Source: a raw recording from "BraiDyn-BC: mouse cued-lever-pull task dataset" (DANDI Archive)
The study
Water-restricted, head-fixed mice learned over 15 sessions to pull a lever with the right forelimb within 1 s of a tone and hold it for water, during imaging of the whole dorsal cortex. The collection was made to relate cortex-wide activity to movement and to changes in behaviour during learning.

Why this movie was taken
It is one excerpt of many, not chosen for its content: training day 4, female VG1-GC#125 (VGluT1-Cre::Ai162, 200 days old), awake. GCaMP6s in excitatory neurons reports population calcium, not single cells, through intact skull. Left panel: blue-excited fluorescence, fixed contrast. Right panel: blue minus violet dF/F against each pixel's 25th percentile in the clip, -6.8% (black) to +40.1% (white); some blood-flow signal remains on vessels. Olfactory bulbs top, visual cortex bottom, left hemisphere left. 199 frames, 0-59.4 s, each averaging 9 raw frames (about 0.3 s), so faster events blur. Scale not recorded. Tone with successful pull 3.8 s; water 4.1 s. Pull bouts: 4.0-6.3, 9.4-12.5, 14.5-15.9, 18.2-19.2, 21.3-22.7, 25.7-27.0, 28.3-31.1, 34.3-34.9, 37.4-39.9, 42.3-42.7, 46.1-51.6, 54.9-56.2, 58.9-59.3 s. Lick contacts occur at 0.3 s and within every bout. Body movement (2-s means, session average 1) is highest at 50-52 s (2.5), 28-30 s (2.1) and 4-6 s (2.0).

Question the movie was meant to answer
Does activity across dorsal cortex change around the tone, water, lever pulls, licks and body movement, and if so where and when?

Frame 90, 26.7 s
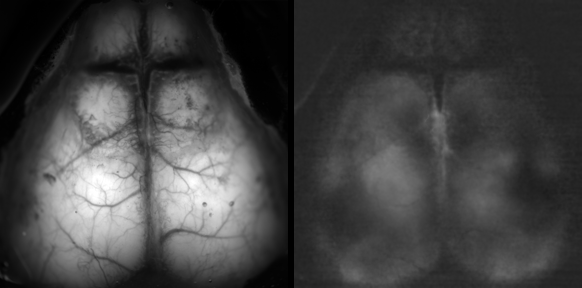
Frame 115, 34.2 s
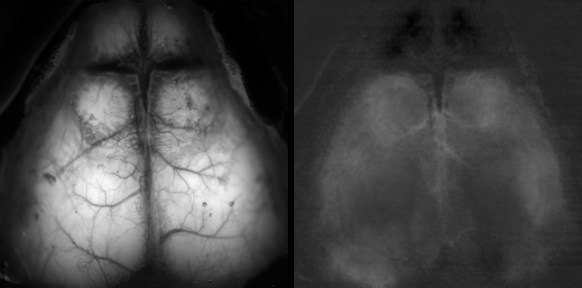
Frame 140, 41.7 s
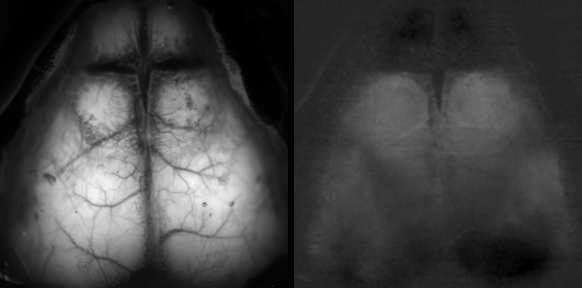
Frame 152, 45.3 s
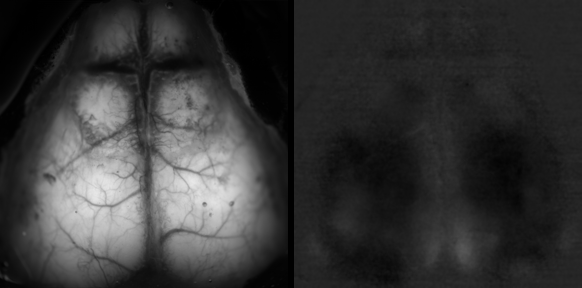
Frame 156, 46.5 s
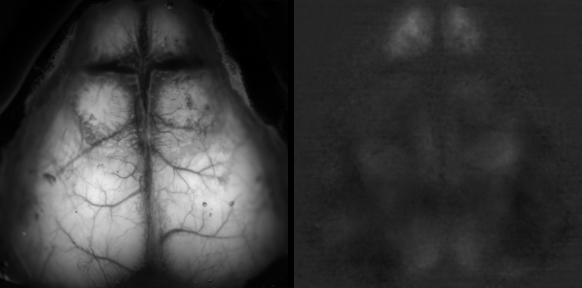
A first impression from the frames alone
Very large, symmetrical frontal-lateral bursts with sparing of central and visual cortex; action-related drive or abnormal discharge. Seen: at 37.2 s both frontal areas reach nearly the top of the display range, with bright lateral margins, while central somatosensory and visual cortex stay near baseline. The rise precedes the pull at 37.4 s. From the notes: a burst occurs at 53.1 s with no pull, lick or tone, and a resting clip of the same mouse shows many similar events. Known: some GCaMP6 lines have abrupt bilateral, frontally weighted abnormal events (PMC5604087). Inference: either a cortical preparatory or arousal event, or abnormal synchrony that sometimes coincides with action. This decides whether the mouse can be used to infer preparation.

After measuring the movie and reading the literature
Seizure-like cortical bursts in two calcium-reporter mice
Two of four mice sampled from a public brain-imaging dataset show brief, very large, mostly two-sided bursts over frontal and side cortex, in one of them also at rest, that resemble abnormal discharges known from other calcium-reporter mice, although the authors wrote that their animals showed no such activity; no electrical recording exists to confirm it.

At 37.2 s both frontal areas and the lateral margin flare together: frontal signal steps from 3% to 15% to 33% over successive 0.3-s frames while central and visual cortex barely change. Frames are still, the frontal blue image is unsaturated, and blue light alone shows the same bursts. Central sparing is the exception (6 of 44 bursts); weak visual involvement is the rule (38 of 44).

Could averaging have made them? Averaging nine raw frames only lowers and widens an event: simulated brief drives keep 66-87% of their height, and 0.1- and 0.2-s drives come out equally wide (0.5-0.75 s), so a true duration under 0.2 s cannot be told here. Each clip is one minute of a long session, so rates are local.

What cannot be tested comes first: there is no electrical recording, and no resting clip of an unaffected mouse. A separate size class was sought and not found in #125, whose peaks grade; #122 does show a gap.

Preparation alone does not explain the bursts. In #125's task clips 8 of 9 and 9 of 11 fall near pull onset, more than chance. Yet the same mouse at rest makes 18 in a minute, 14 of them with little movement and none tied to a pull, and the mean map matches the task map (r=0.96). Burst size does not grow with movement, whereas central cortex in every task clip does. Bursts occur in 2 of 4 mice. In low-movement periods of task clips, affected mice show 11 bursts in 61 s; #51 and #124 show none in 42 s.

Size, rate and bilateral antero-lateral spread agree with interictal-like events published for other GCaMP6 lines (PMC5604087). I put abnormal synchrony at 0.65, large normal quiet-wake events at 0.22.

Evidence that weakens a behavioural link: in #122 only 3 of 6 bursts are near a pull (p=0.22); on day 3 bursts surround pull onset but do not reliably precede it (5 of 11, p=0.25); cued and uncued pulls do not differ significantly (p=0.23; pooled 0.32).

The data paper states that its animals showed no aberrant short, large calcium activity, citing Fig. S2a,b, which I could not see. These clips sit poorly with that for two mice; which animals or thresholds it used is unknown. The event type is known; the case in VGluT1-Cre::Ai162 I did not find in print, though the likely line-description paper was closed to me. Practically, pull-aligned averages from #125 should not be read as preparation until bursts are modelled or removed; #122 needs checking. The deciding test is a 30-Hz prominence-width plot of frontal cortex for every resting mouse, then frontal LFP.

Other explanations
A. Normal action-preparatory or movement activity as the source of all bursts, about 0.10. For: 8/9 main and 9/11 day-3 bursts near pull onset (p<=0.014), robust to burst threshold 10-26 (p<=0.025). Against: 0/18 at rest pull-linked with similar size and map; #125 pulls without bursts; #51 and #124 pulls average about 9% and 3%, slow.

B. Large but normal up-state or arousal events of quiet wakefulness, about 0.22. For: graded sizes, variable maps, rest context, low movement. Against: 0 bursts in 41.7 low-movement seconds of #51 and #124. Not excluded: those are task clips, not rest, and only two mice.

C. Mixture of preparation and abnormal discharge in task clips: compatible with the best explanation and likely; a separate central response follows 37.2 s during the pull.

D. Imaging, blood-flow, averaging or display artefact, about 0.03. Bright midline vessels after bursts are consistent with residual blood signal.

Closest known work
Nearest: PMC5604087 (Steinmetz 2017, opened). SAME: brief >10% dF/F, nearly always bilateral, antero-lateral events, usually weak in visual cortex, about 0.1-0.5 Hz in LFP, only some animals. DIFFERS: Ai162 is not in its Table 2 (Slc17a7-Cre;Camk2a-tTA;Ai93 1/5, Slc17a7-Cre;Ai95 0/7); it had LFP confirmation; it reports no obvious behavioural manifestations. 
LEFT AS NEW: candidate events in two VGluT1-Cre::Ai162 mice of a dataset declared free of them, and their clustering at pull onset in one mouse. 
PMC12307678 (opened): same mice; states absent. 
PMC9671502 (opened by keyword): self-initiated lever pulls in Ai93/Ai94 mice with pre-movement limb-cortex oscillations; no match for epilep* or aberrant. 
PMC5550430 (not opened; abstract): drug-induced interictal events in widefield imaging. 
Daigle 2018, which I recall as the Ai162 line description, was not readable.

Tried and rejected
Motion, saturation and violet-subtraction artefacts: rejected. Averaging as the maker of bursts: rejected by simulation. Burst size rising with movement: not found in affected mice. Single size class: not found in #125. Single fixed map: rejected. General central sparing: rejected, 6/44. Burst-pull coupling in #122: not significant at any threshold or window. Bursts reliably before pulls on day 3: not significant. Cued/uncued difference: p=0.23, 0.32. Ten searches found no report of such events in Ai162.

